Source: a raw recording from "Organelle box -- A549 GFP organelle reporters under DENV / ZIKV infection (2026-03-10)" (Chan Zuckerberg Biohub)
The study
Live A549 human lung adenocarcinoma cells, each well carrying one GFP-tagged organelle marker, were imaged in 3D every 6 hours on a spinning-disk confocal in two uninfected wells, a Dengue-infected well and a Zika-infected well.

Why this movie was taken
It is one of 32 uninfected control fields with this marker (wells A1 and B1; this one is B1), a comparison for 8 Dengue and 16 Zika fields. It was not chosen for what it shows and may be uneventful. Left: GFP-tagged NPM1, a nucleolus marker, as the archive's maximum projection, which may not span the cells' whole depth; gamma 0.7, and the brightest parts can saturate. Right: label-free phase of the same field, one plane. 0.353 µm per pixel. Only 4 frames, at 0, 6, 12 and 18 h after the first; cells can move, divide or detach unseen between them. No virus was added to this well. Bleaching, drift and focus are not corrected. Fields of one well may overlap and are not independent replicates.

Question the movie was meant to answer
Without virus, what do the NPM1 signal and the cells' number, shape and position look like over 18 h, and does anything change?

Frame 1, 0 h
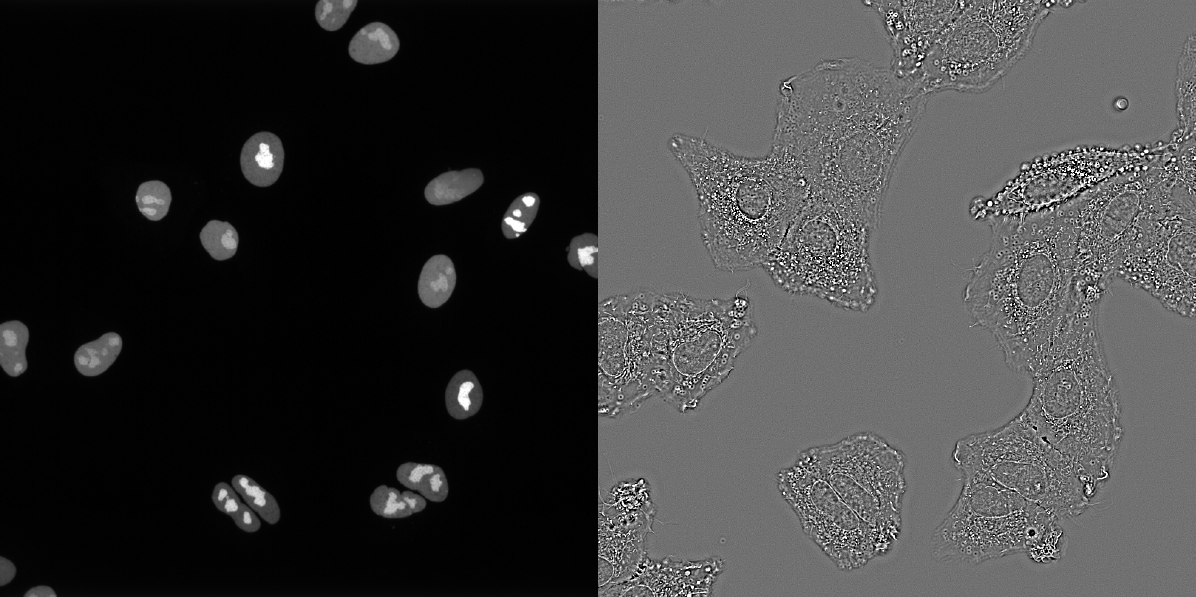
These A549 cells are in interphase, sitting in loose islands with open substrate around them. GFP-NPM1 reports the nucleolus, where ribosomes are built. NPM1 forms pentamers that, in other work, condense with ribosomal RNA and proteins into the outer granular layer, where pre-ribosomal particles are assembled (PMC4786410). It exchanges with a nucleoplasmic pool and disperses when the nucleolus disassembles in mitosis or under some stresses. This uninfected well shows how much the marker and cells vary without virus, the baseline for judging Dengue and Zika fields.

About 18 nuclei, some cut by the field edge, hold NPM1 within smooth outlines, and none shows the dispersed signal of a mitotic cell. Most cells are flat and spread, with granular cytoplasm. The cells differ most in how they share NPM1 between compartments. In some nuclei the nucleoli are at least 3 to 7 times brighter than the nucleoplasm; in others only about twice. Whole-nucleus signal is similar in both, and the weak-contrast nuclei hold about 1.4 times more NPM1 in the nucleoplasm. Unequal tag expression alone therefore does not explain the difference; weaker nucleolar retention does, whether through cell state, stress (which in other work sends NPM1 into the nucleoplasm, PMC5133708) or an altered tagged protein. The narrow, refractile, probably thicker cell has the least contrast, perhaps partly from blur. Two close pairs of nuclei with matching NPM1 levels are probably recent sisters, though phase shows only abutting nuclear outlines in the more elongated pair, so one binucleate cell is possible there.

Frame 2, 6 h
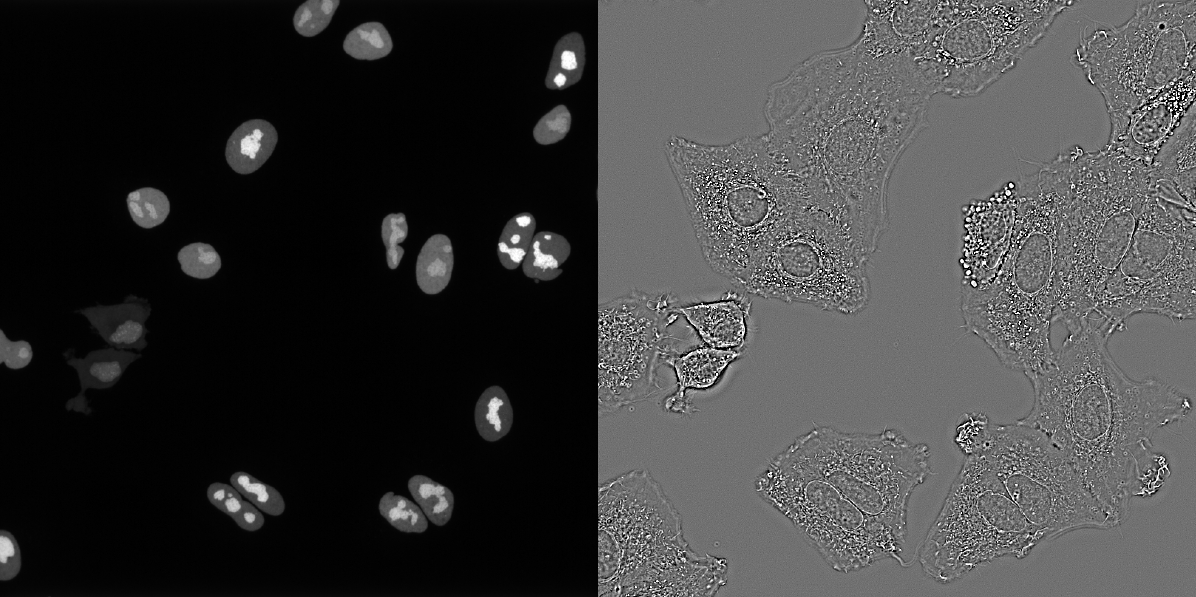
One cell divided within these 6 h, and its daughters are rebuilding their nuclei. Where a bean-shaped nucleus sat in the left island, two small, refractile, angular cells now lie side by side. Both hold NPM1 throughout the cytoplasm as well as in a dim nucleus, the pattern expected just after mitosis. Over a third of their signal is cytoplasmic, and together they carry roughly 80% of the mother's total, so the dimness is mostly redistribution rather than loss of NPM1. In other work, NPM1 spreads through the cell when the envelope and nucleolus disassemble, then is reimported and regathers as rRNA synthesis resumes. The faint nuclear patches are probably re-forming nucleoli, though mitosis itself was not seen.

The narrow refractile cell has probably shortened against its neighbour. Its nucleus, if it is the same cell, is now constricted and shows a nucleolar strand. Its total NPM1 has barely changed, so the strand probably became clearer through focus or nuclear shape rather than because much of the nucleus had been outside the projection; squeezing or early damage could explain the constriction.

Elsewhere, interphase cells crawl, rotate and reshape, yet several bright nucleoli keep recognisable forms, and weak-contrast nuclei stay weak. The count rises to about 20, partly because cells entered at the right.

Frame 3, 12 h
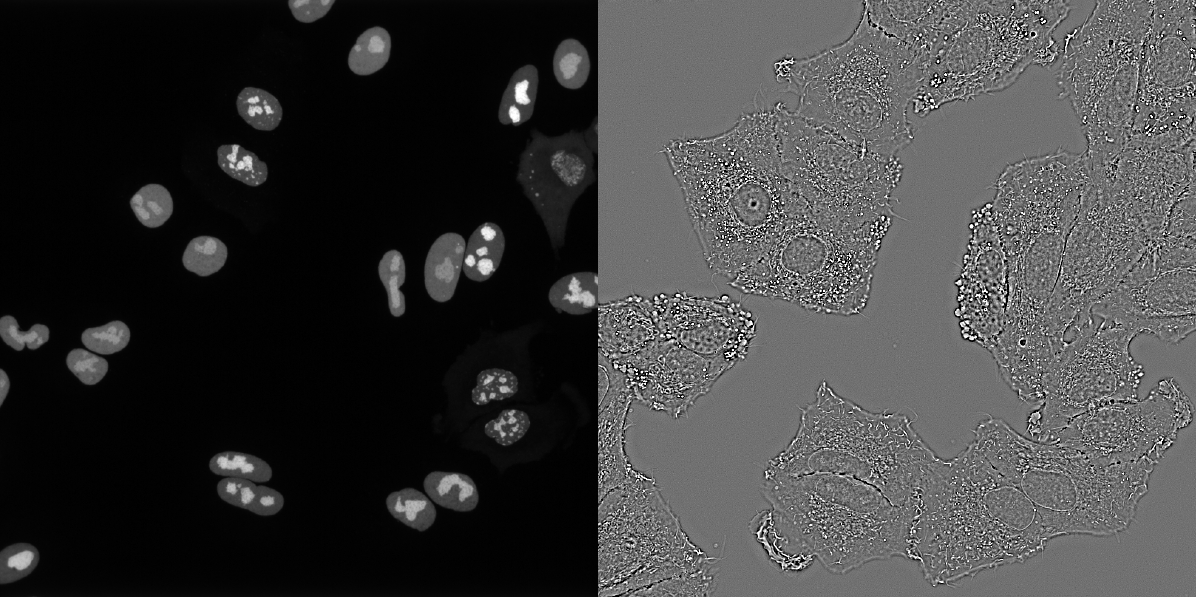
Three pairs of new daughters have appeared, and their nucleoli are at different stages of rebuilding. In the upper island and lower right, pairs now occupy the sites of single nuclei. Both pairs hold several nucleolar fragments among tiny NPM1 foci, probably prenucleolar bodies, which in other work carry processing factors that later join nucleoli around active rDNA. The lower pair has finer fragments and more cytoplasmic NPM1, so it is probably younger.

A cell near the right edge looks earlier still: about half its NPM1 is in the cytoplasm, with a few discrete foci there, and its nucleus is mottled without distinct nucleoli. A second cell with cytoplasmic NPM1 touches it, cut by the field edge. The two are probably fresh sisters whose mother was at or beyond the edge, which makes stress a weaker explanation.

The daughters seen at 6 h have cleared cytoplasmic NPM1, formed distinct nucleoli and spread, supporting the post-mitotic reading. Their nucleoli are again only about twice as bright as the nucleoplasm, as in their mother, while the upper-island daughters have the strong contrast of the nucleus they replaced. The constricted nucleus persists with its nucleolar strand, favouring squeezing over early damage. A sharp phase boundary now lies between the elongated nuclei in the lower island, so they belong to two cells. The bright touching pair has probably separated. Nuclei number about 25, through division and edge entry.

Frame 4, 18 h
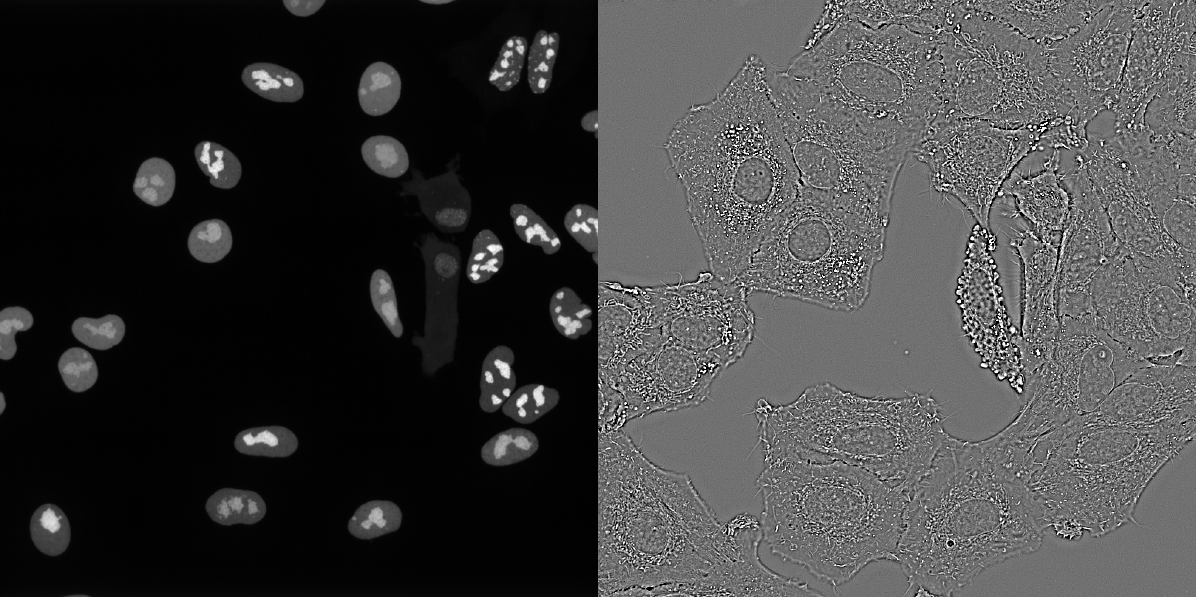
Two more cells have probably divided, so uninfected A549 cells keep dividing throughout these 18 h. In the right island, two narrow neighbours carry NPM1 throughout their cytoplasm, which holds nearly half their signal, and have small, dim, finely mottled nuclei, as expected of daughters that have only begun reimporting it. The large, weak-contrast nucleus there at 12 h was probably the mother: together the pair carries about 80% of its NPM1, as the 6 h pair did of theirs. A similar weak-contrast interphase nucleus has appeared just above them without an obvious source, so that nucleus may instead have moved. At upper right, a paired set with tiny foci and little cytoplasmic NPM1 sits near a former single bright nucleus, keeps its strong nucleolar contrast, and looks further along.

Both 12 h pairs have lost most foci and hold fewer or larger nucleoli, consistent with prenucleolar material joining them; the lower pair's largest nucleoli have grown from about 8-13 to 20 µm². The mottled cell and its edge-cut neighbour are gone, and two nuclei with distinct nucleoli lie nearby; they are probably the same pair, rebuilt, weakening the stress reading.

The refractile cell has elongated and its nucleus is smooth again, favouring reversible squeezing. Nuclei number about 30, partly through edge entry, and cells now cover about three-quarters of the field, against just under half at 0 h. No cell is visibly dying, and dispersed NPM1 alone would not indicate infection.

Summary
These uninfected A549 cells kept growing, moving and dividing, and their nucleoli were rebuilt after each probable division. NPM1 exchanges between nucleoplasm and nucleolus, where in other work it condenses with rRNA and helps assemble ribosomal subunits (PMC4786410). At 0 h all visible cells were in interphase, with NPM1 confined to about 18 nuclei of two kinds: strong nucleoli in a dim nucleoplasm, or weak nucleoli in a brighter one, with similar total NPM1. By 6 h one left-island cell had been replaced by two small cells with dim nuclei and cytoplasmic NPM1, as expected just after mitosis. By 12 h these had cleared the cytoplasm and formed nucleoli, two new pairs showed nucleolar fragments among tiny foci, and a third, probably younger pair lay at the right edge. By 18 h the fragments had given way to fewer or larger nucleoli, consistent with prenucleolar material joining them, and two more probable pairs had appeared. Non-dividing cells stayed spread and granular, and many kept similar nucleoli. Nuclei reached about 30, partly by edge entry. Mitosis itself was never caught in this field.

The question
This movie answers it partly. Without virus, most cells keep NPM1 nuclear, with one to several nucleoli that are either about twice as bright as the nucleoplasm or at least three to seven times brighter (all frames). Median NPM1 per whole nucleus stays within about 10%, with no lasting trend. Nuclei rise from about 18 to 20, 25 and 30, and cell cover rises from just under half to about three-quarters of the field. Cells crawl and reshape; no cell visibly dies. The clear NPM1 change is temporary: cytoplasmic signal and small foci in probable daughters (6, 12, 18 h), resolving within one interval in those followed (6 to 12 h, 12 to 18 h). Infected fields need comparison with this post-mitotic pattern and with the weak-contrast cells. Other control fields add a caution: another field of this well has an anaphase cell with dispersed NPM1, and also spread cells whose NPM1 appears dispersed for all 18 h. Six-hour gaps leave mitosis and some identities unseen, edge entry prevents a division rate, and one field cannot describe the well or show any virus effect.

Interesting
1. The sharing of NPM1 between nucleolus and nucleoplasm, rather than its total level, seems to be inherited. Left-island daughters regain their mother's ratio of about 1.8; upper-island, lower-right and probable upper-right daughters regain strong contrast like the nuclei they replaced (ratios of about 4.5 or more). Intermediate nuclei are few, and the same two groups appear in three other control fields. This could reflect a mixed population of tagged cells, such as differently tagged or altered NPM1, or stable differences in rRNA production; sustained nucleolar stress is less likely in cells that divide. Confidence is moderate to high for the two groups and moderate for inheritance, from four families. Test: clone each type, sequence the tagged locus, and measure nascent rRNA and NPM1 exchange.

2. The refractile cell's nucleus is constricted at 6 and 12 h, then smooth and elongated at 18 h, with NPM1 still nuclear and its total nearly constant. It may tolerate reversible squeezing by neighbours or its own cytoskeleton. Confidence is moderate because identity is inferred. Test: lamin and actin imaging in 3D, with myosin inhibition.

3. The elongated probable sisters in the lower island have matching NPM1 levels until 12 h, but at 18 h one has a compact bright nucleolus and the other dimmer fragments, with nucleolar peak brightness about a third lower than before. The second could be nearing mitosis, stressed, or differently placed in depth. Confidence is low. Test: imaging every few minutes with a cell-cycle reporter and full-depth stacks.

